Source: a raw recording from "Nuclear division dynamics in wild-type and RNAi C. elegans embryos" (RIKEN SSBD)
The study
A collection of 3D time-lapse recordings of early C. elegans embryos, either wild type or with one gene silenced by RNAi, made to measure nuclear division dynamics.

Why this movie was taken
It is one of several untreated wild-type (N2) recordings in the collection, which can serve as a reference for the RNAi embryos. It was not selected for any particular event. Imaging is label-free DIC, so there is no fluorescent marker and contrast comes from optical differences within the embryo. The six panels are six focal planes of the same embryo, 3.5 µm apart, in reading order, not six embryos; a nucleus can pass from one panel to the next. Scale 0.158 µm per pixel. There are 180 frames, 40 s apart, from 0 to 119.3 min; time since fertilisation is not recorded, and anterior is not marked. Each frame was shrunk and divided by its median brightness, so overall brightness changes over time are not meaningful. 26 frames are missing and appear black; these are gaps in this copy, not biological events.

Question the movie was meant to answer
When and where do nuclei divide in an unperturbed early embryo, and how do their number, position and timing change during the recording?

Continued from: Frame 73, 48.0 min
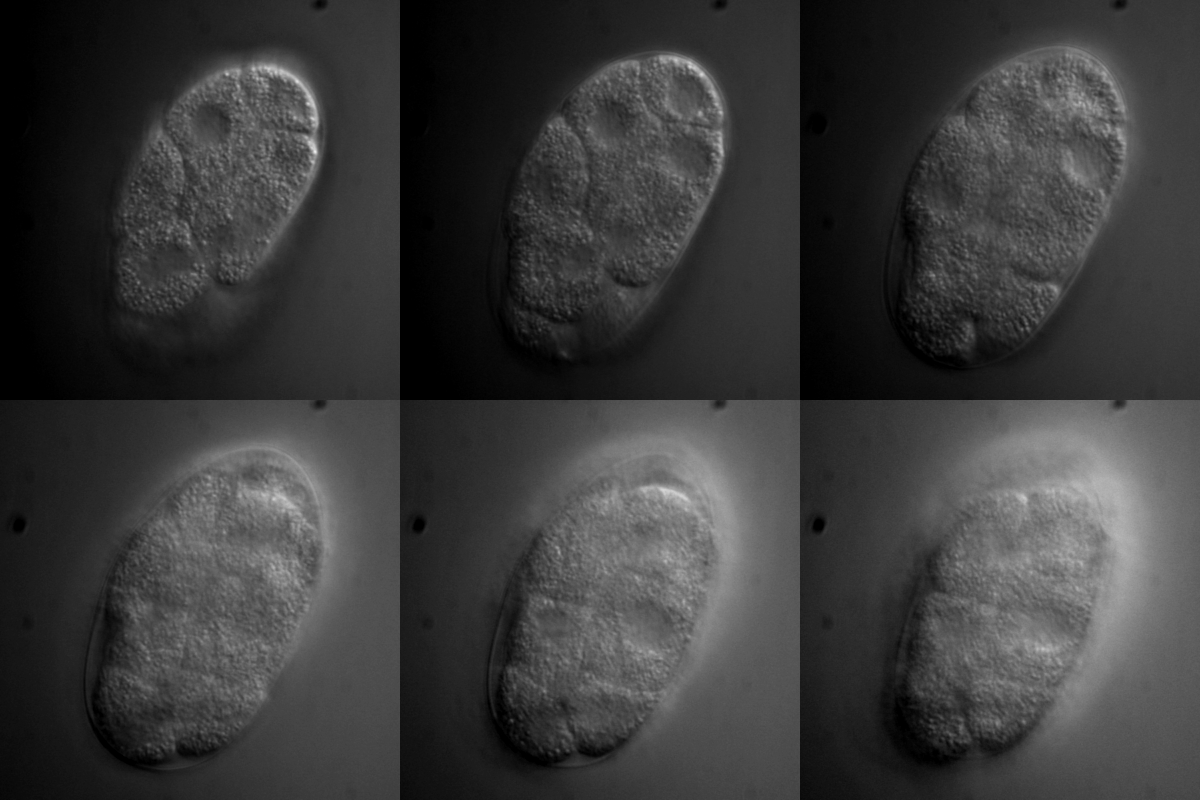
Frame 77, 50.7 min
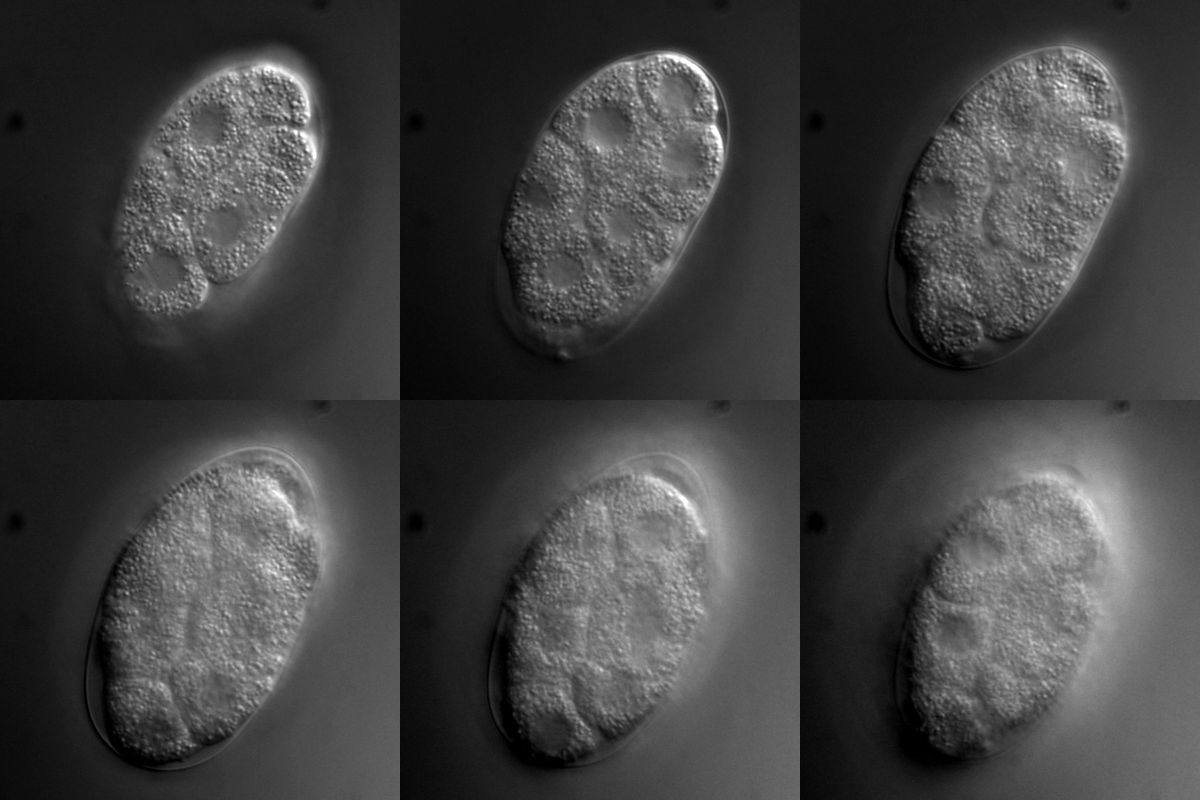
The eight AB descendants finish cytokinesis and rebuild their nuclei, so the embryo stays at about twelve cells while the EMS daughters approach their own division. Smooth nuclei become distinct in AB descendants between about 48.7 and 50.7 min, including both probable ABpl daughters in the shallow planes and cells at the anterior pole in the fourth and fifth. Nuclear import is probably refilling them, as after earlier rounds. Borders also sharpen through the middle planes, and the newly separated cells round up beside their neighbours.

E keeps a large, crisp nucleus until 50.0 min, so its softness at 48.0 min was probably focal rather than mitotic. At 50.7 min its edge is softer in the third plane, but the nucleus is still recognisable in the second and third, so E has not clearly entered mitosis. MS is further along: its nucleus loses definition in the fifth plane from about 49.3 min and is large and diffuse by 50.7 min, probably nearing envelope breakdown, although deep-plane blur makes this less certain. Neither cell has visibly cleaved, and C and P3 remain in interphase, so the lineage order of AB, then EMS daughters, then P2 daughters appears to continue.

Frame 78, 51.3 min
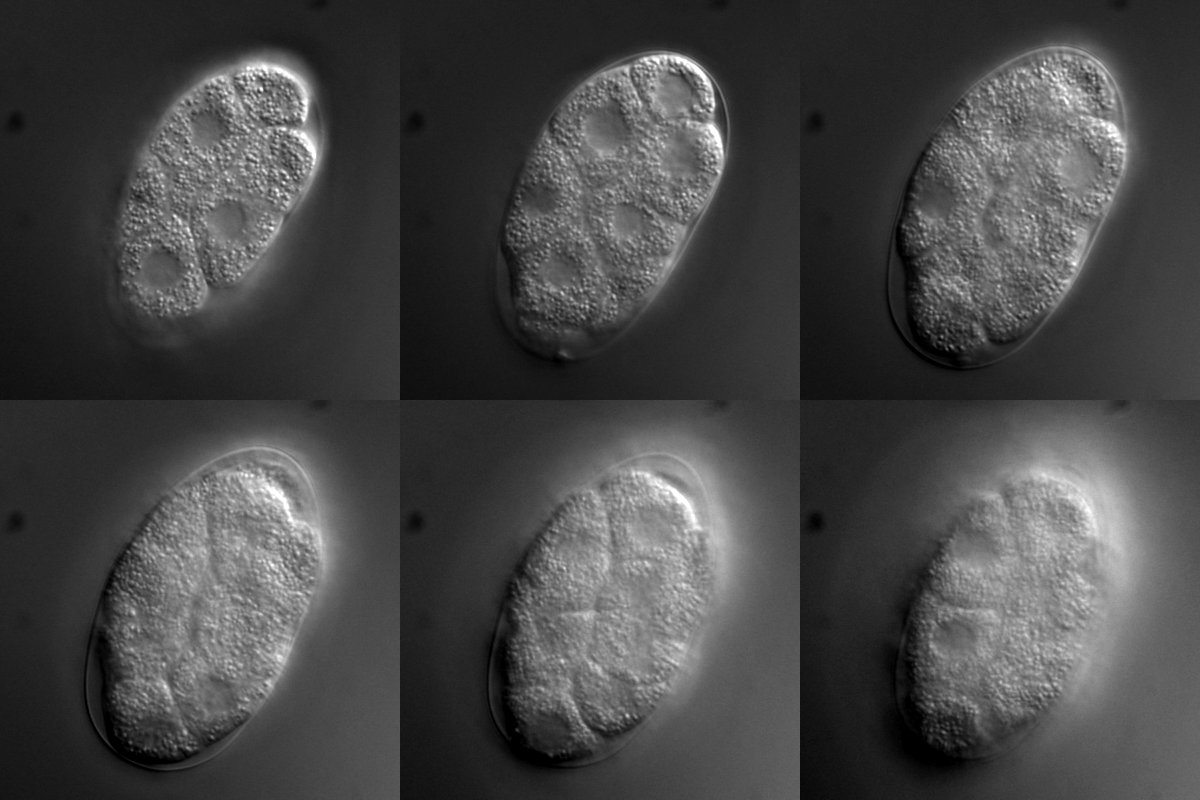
MS probably progresses through mitosis, while the embryo stays at about twelve cells. In the fifth plane its granule-poor region has no crisp nuclear edge and now looks longer along the embryo's axis. This fits a spindle assembling or elongating, and MS is known to divide roughly anterior-posteriorly, but deep-plane blur keeps the stage uncertain. No furrow is clear.

E's nucleus is still outlined in the third plane, so E lags MS. P3 and C also hold sharp interphase nuclei.

The AB descendants remain in interphase, with smooth nuclei in the shallow and deepest planes. In the deep planes, the boundaries between AB descendants and their neighbours become much crisper, including a longitudinal interface and a transverse one meeting it. Cells may be flattening together as post-mitotic cortical tension falls and cadherin contacts mature, although a slight focal change could also sharpen these borders within 40 s.

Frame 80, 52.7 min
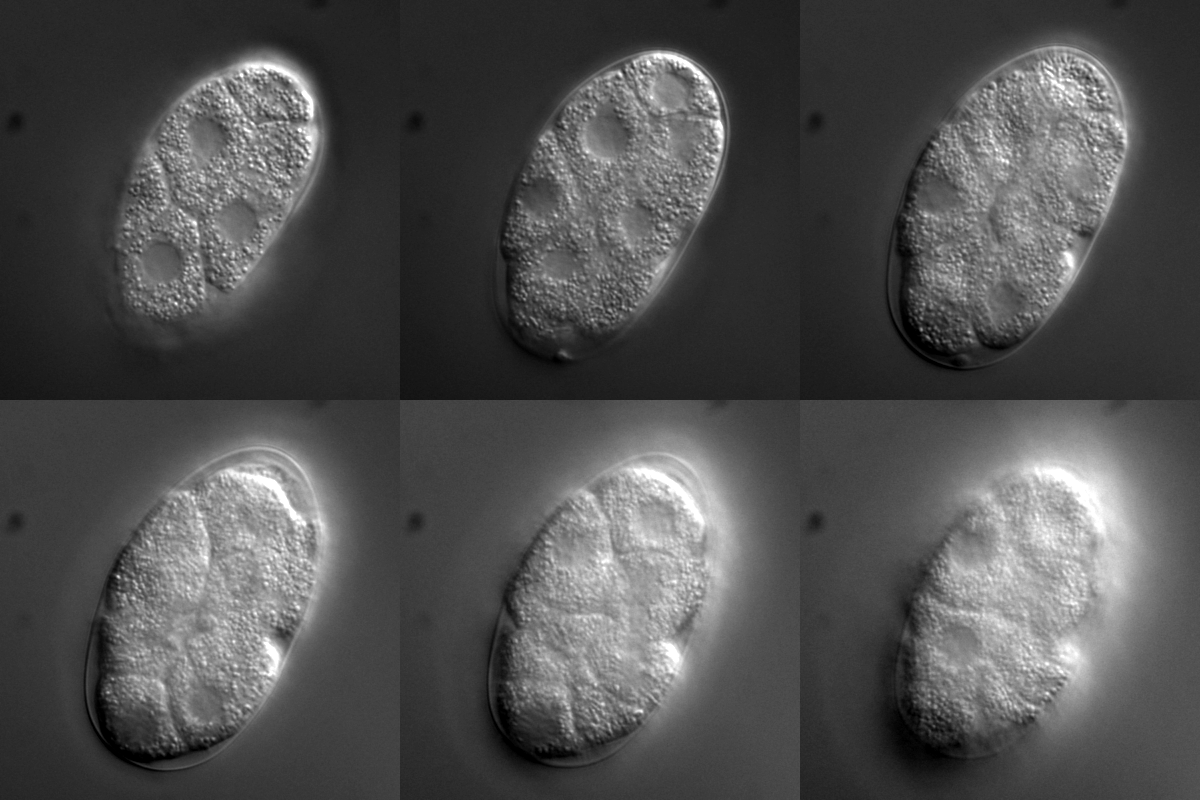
MS is probably in cytokinesis, with E just entering mitosis, while the eight AB descendants remain in interphase. A cleft has opened on the ventral flank at the level of the former MS nucleus and recurs from the third to the sixth plane, so it is a real change of surface shape. In the fifth plane a faint granule-poor strip passes inward from the cleft between two cell bodies, one anterior and one posterior to it. MS's cleavage furrow is the likeliest reading, and its position fits a division along the anterior-posterior axis. No pair of daughter nuclei has re-formed, so completed division is not established.

E's nuclear outline is now blurred in both the second and third planes, where P3 and C stay sharply outlined nearby. Loss across two planes favours envelope breakdown over a focal shift. The notch between E and P3 has meanwhile flattened, leaving a smoother ventral outline, perhaps because E is rounding against its neighbour.

The AB nuclei remain smooth and round, consistent with continued interphase. The EMS daughters therefore divide before C and P3, with MS ahead of E.

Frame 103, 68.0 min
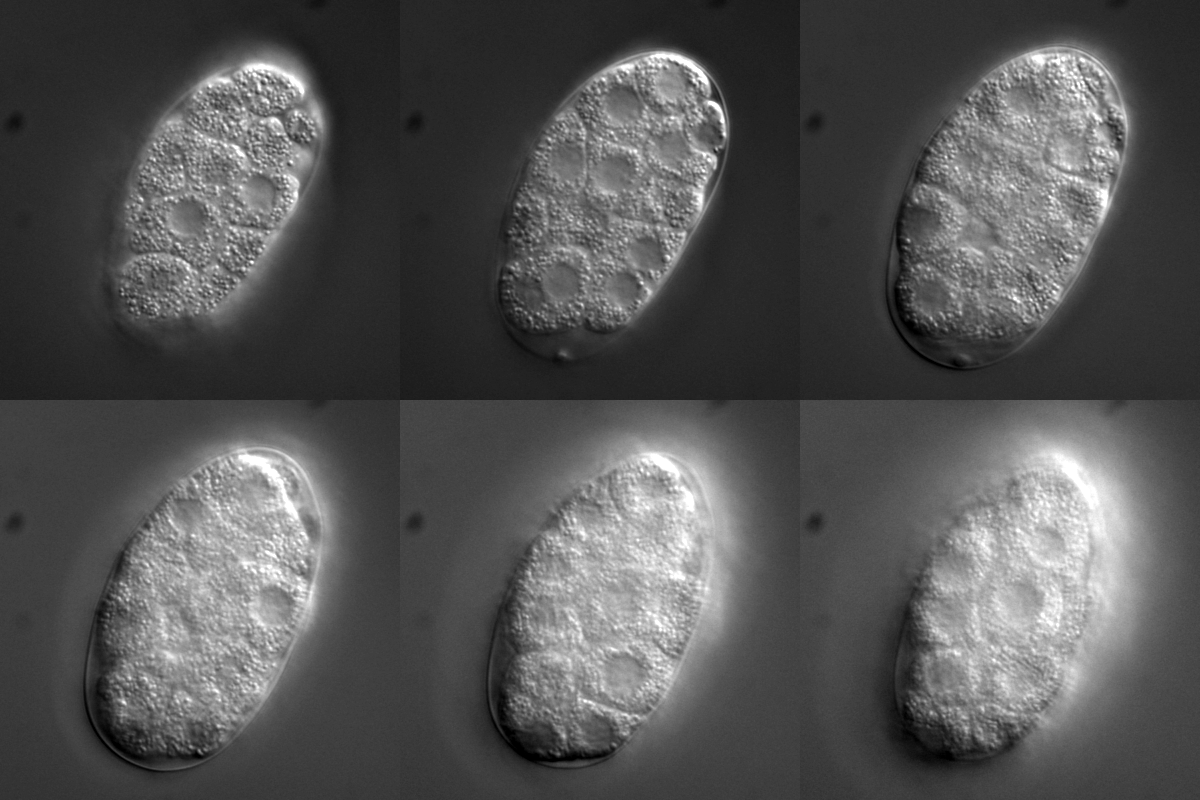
The embryo completes another round of division, going from about twelve cells to roughly two dozen, with lineages still on separate clocks. MS splits first: by 53.3 min a border runs inward from the ventral cleft in the deepest planes, and daughter nuclei lie on either side by 55.3 min. E furrows at 54.0 min, leaving Ea anterior and Ep beside P3, both with nuclei by about 56 min. C's nucleus gives way to a long clear zone by 56.0 min, a cleft opens beside the rounded cell by 58.0 min, and paired nuclei appear at 60.0 min.

The AB descendants then divide as a wave. Their nuclei are mostly crisp at 60.6 min, stretch or fade by 62.6 min, and give way to rounded smaller cells at 63.3 min and small re-formed nuclei by about 65 min. Their smaller size fits cleavage without growth. The nuclei of Ea, Ep and both MS daughters persist through this wave.

P3 follows: its nucleus loses definition by about 64 min, and from 64.6 min a small cell bulges from the posterior ventral flank beside a larger one, fitting an unequal division into P4 and D. The deep surface clefts have closed, probably as mitotic tension eased and adhesion recovered.

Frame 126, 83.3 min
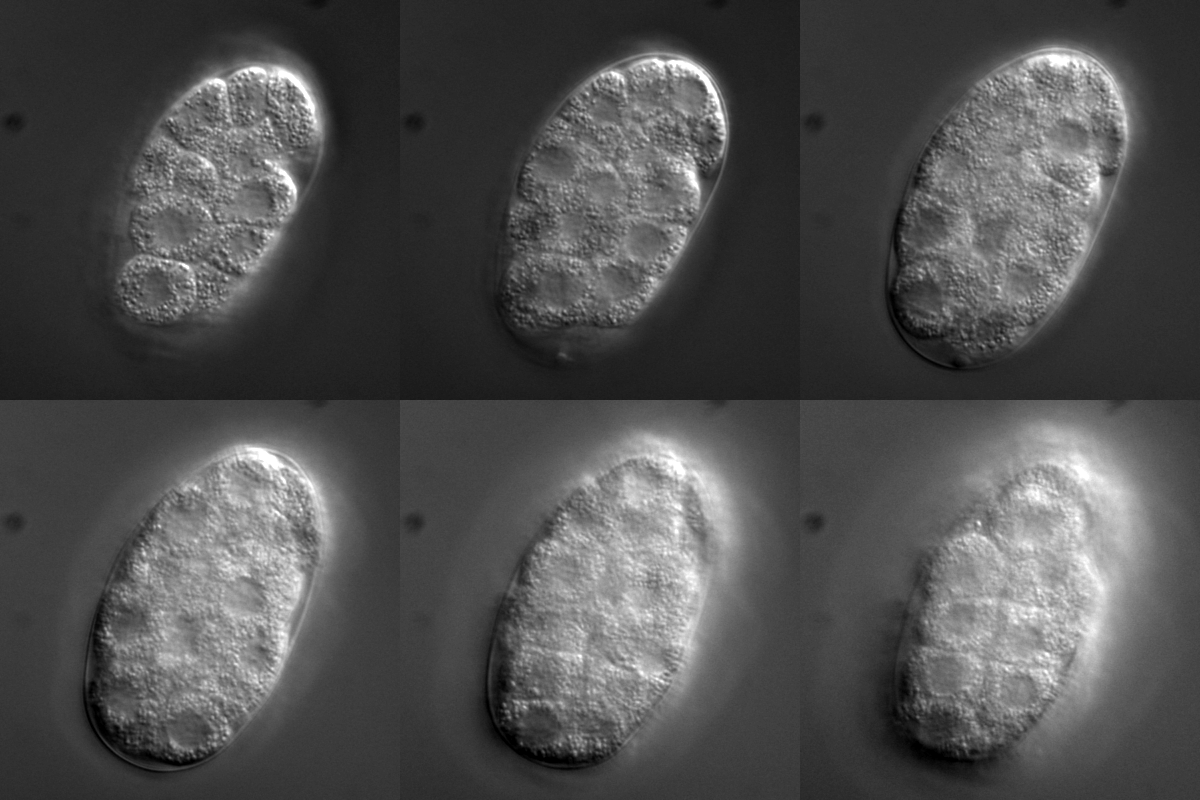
Gastrulation probably begins in this interval, as Ea and Ep start to sink inward while most AB descendants wait in interphase. Followed continuously since E divided, Ea's nucleus stays near the ventral surface until about 76 min, then moves about 4 µm dorsally by 83.3 min. The surface over it also draws away from the eggshell, leaving a ventral notch. Ep's nucleus shifts about 2 µm after 80 min. Not all nuclei share this shift, as a C daughter's nucleus keeps its dorsoventral position. In other work, internalisation starts at the 26-cell stage, when apical myosin constricts Ea and Ep (PMC3583717, PMC10081768); forces are not visible here.

The MS daughters divide just before: both nuclei fade by 71.3 min, rounded cells with clefts appear by 72.6 min and more, smaller nuclei by 76.0 min. Nuclei in C's two daughters fade by 80.6 min, and clefts then separate rounded cells.

The AB nuclei stay mostly crisp through 80 min, but several are flattened or diffuse by 83.3 min. A shallow anterior cell rounds up and a deep dorsal cell bulges beside a new cleft, fitting rising mitotic tension. This wait is longer than the previous AB interphase, as expected for lengthening embryonic cycles.

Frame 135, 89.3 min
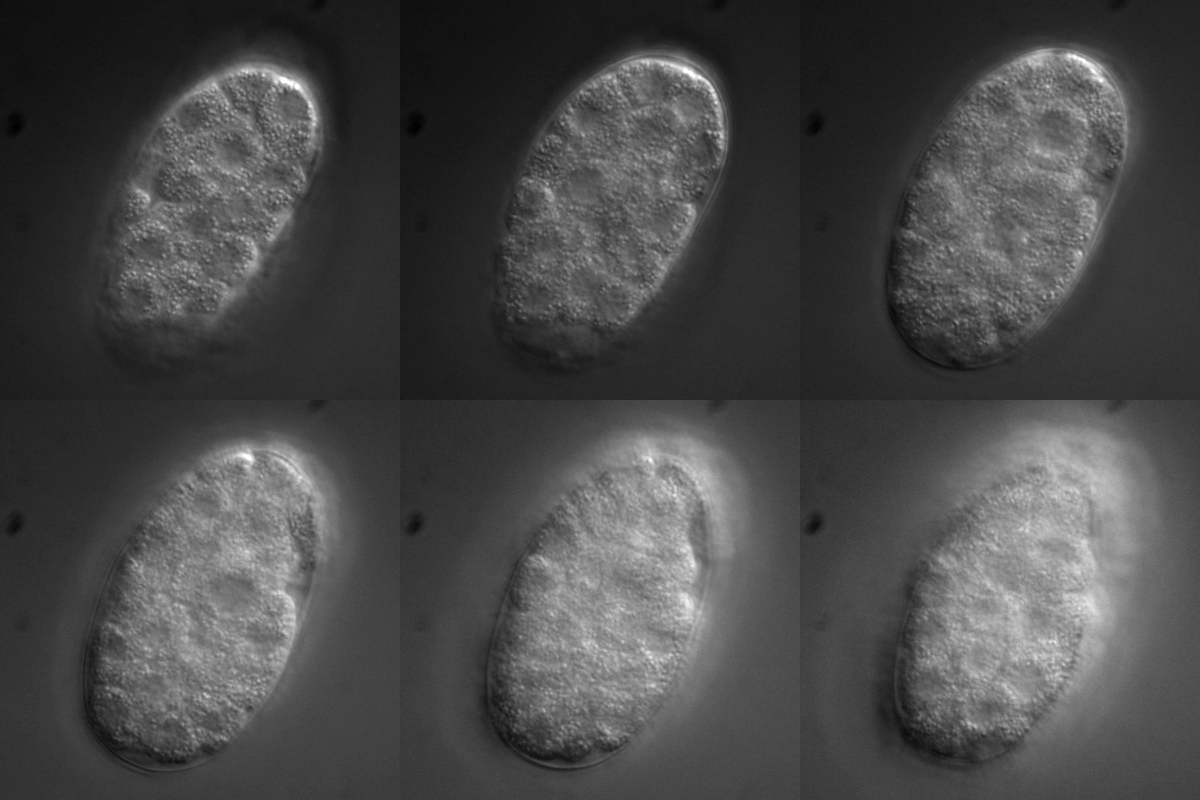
Most AB descendants divide in another near-synchronous wave, raising the embryo to probably forty-odd cells, although an exact count is not possible. The large nuclei of the anterior and middle cells disappear or blur mainly between 83.3 and 86.6 min. The rounded shallow anterior cell loses its nucleus by 85.3 min, supporting its mitotic reading. Clefts then cut the anterior margin and deep dorsal flank at 86.6–87.3 min, and by 89.3 min smaller nuclei and smoother outlines return, as expected when cells flatten after cytokinesis.

Cells near the posterior pole keep smooth nuclei during the wave, fitting C descendants that divided earlier. Ep in the third plane and Ea in the fourth also keep large nuclei, as expected from their long cycle.

Internalisation continues meanwhile. Ep's nucleus moves another 2–3 µm from the ventral surface, and a small cell, probably P4, which had bulged at the posterior ventral flank, now lies partly between it and the eggshell. Ea's nucleus stays deep. The ventral notch largely fills in the shallow planes but remains in deeper ones, so covering is incomplete. Mitotic rounding of neighbours may add to the surface relief, but it would not by itself carry these nuclei inward.

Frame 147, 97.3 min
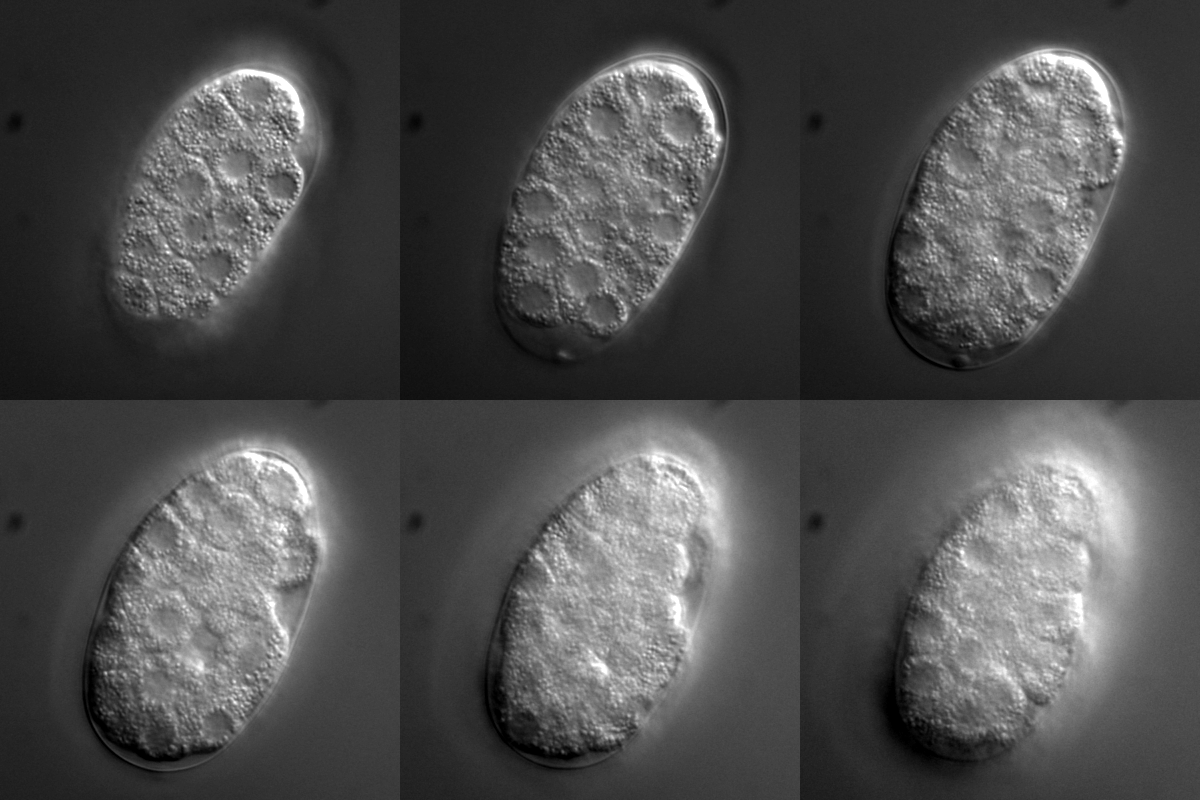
The sunken E daughters appear to enter their own division while AB descendants return to interphase. Ea's nucleus blurs from 90.0 min and is lost by about 92 min; Ep's stays clear until 92.6 min and is gone by 94.6 min. Neighbouring AB nuclei sharpen over the same minutes, so focus is not the cause. This is about 37–40 min after E cleaved, close to the 40–42 min known for Ea and Ep, roughly twice the cycle of the MS daughters (PMC4152275). Each nucleus has moved about 5 µm or more from its early place near the ventral surface.

Neighbours are closing over them. In the third plane the small posterior cell, probably P4, now with a clear nucleus, sits between Ep and the eggshell. The recess in the fourth and fifth planes stays open through 94.6 min, with another nucleated cell at its anterior lip. By 96.0–97.3 min the small posterior cell bulges into it in the fourth plane.

The AB nuclei enlarge and become round, most clearly in the two shallowest planes, and the anterior cells pull back from the eggshell. In the deepest plane, ventral cells become sharply outlined from 93.3 min, then rounded and separated by clefts by 97.3 min, possibly MS descendants dividing out of step with AB.

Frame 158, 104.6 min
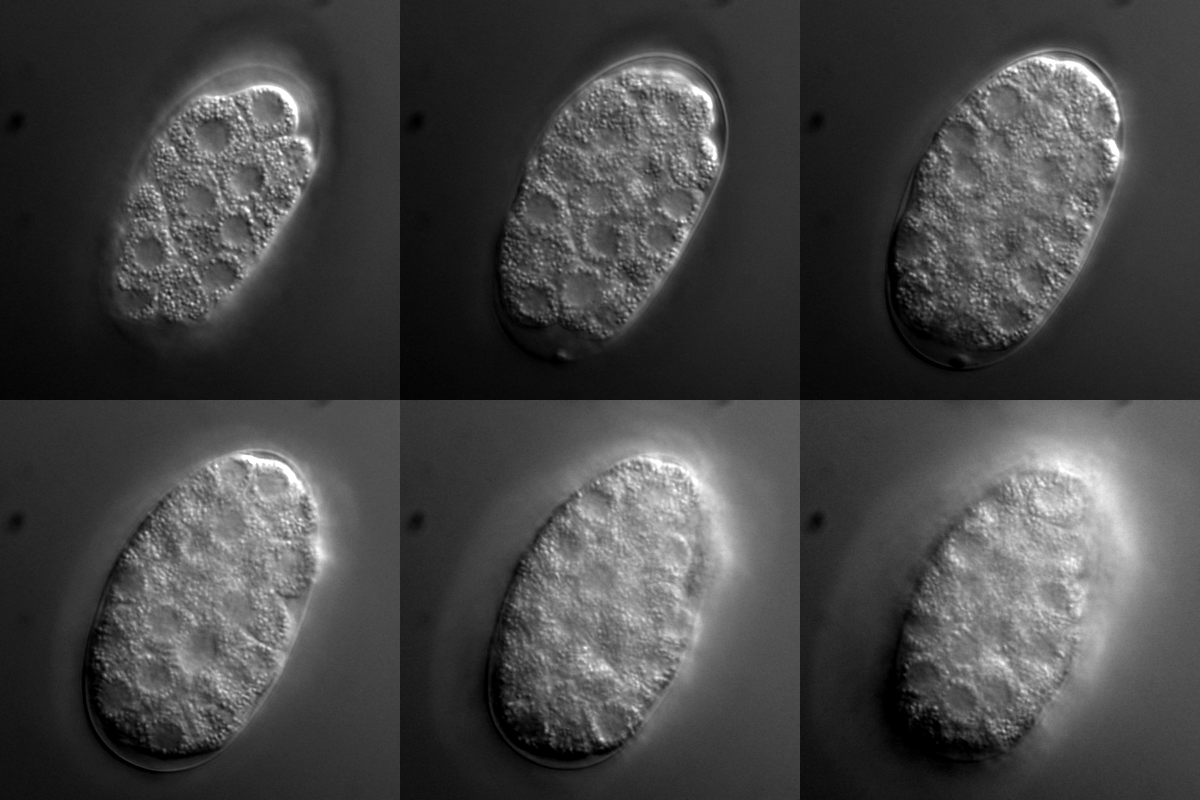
The embryo closes its ventral recess while most AB descendants remain in interphase, about 15 min after their last wave. The small posterior cell, probably P4, keeps its nucleus as it comes into the fourth plane by 101.3 min, and with more anterior neighbours it fills the recess in the fourth and fifth planes. A nearly continuous row of small nucleated cells runs there by 104.6 min. Because Ea's and Ep's nuclei had already sunk from this surface before they faded, the row most likely seals over E-lineage cells, as mesodermal neighbours do in other work (PMC3583717). Individual E daughters are not resolved beneath it, and relaxation after nearby divisions may help the closure.

Smooth, round AB nuclei persist through 104.6 min in the shallow anterior and middle cells, with no coordinated loss, extending the lengthening of their cycles.

The local deep-ventral division is probably complete. The clefts between its rounded cells close by about 100 min, and small nuclei become distinct there and nearby by 101.3–104.6 min. MS identity remains tentative.

Posterior cells draw away from the eggshell in the shallowest plane, with a notch between two of them. Two nuclei fade from the second plane while others appear above and below, through either displacement or division, possibly of C descendants.

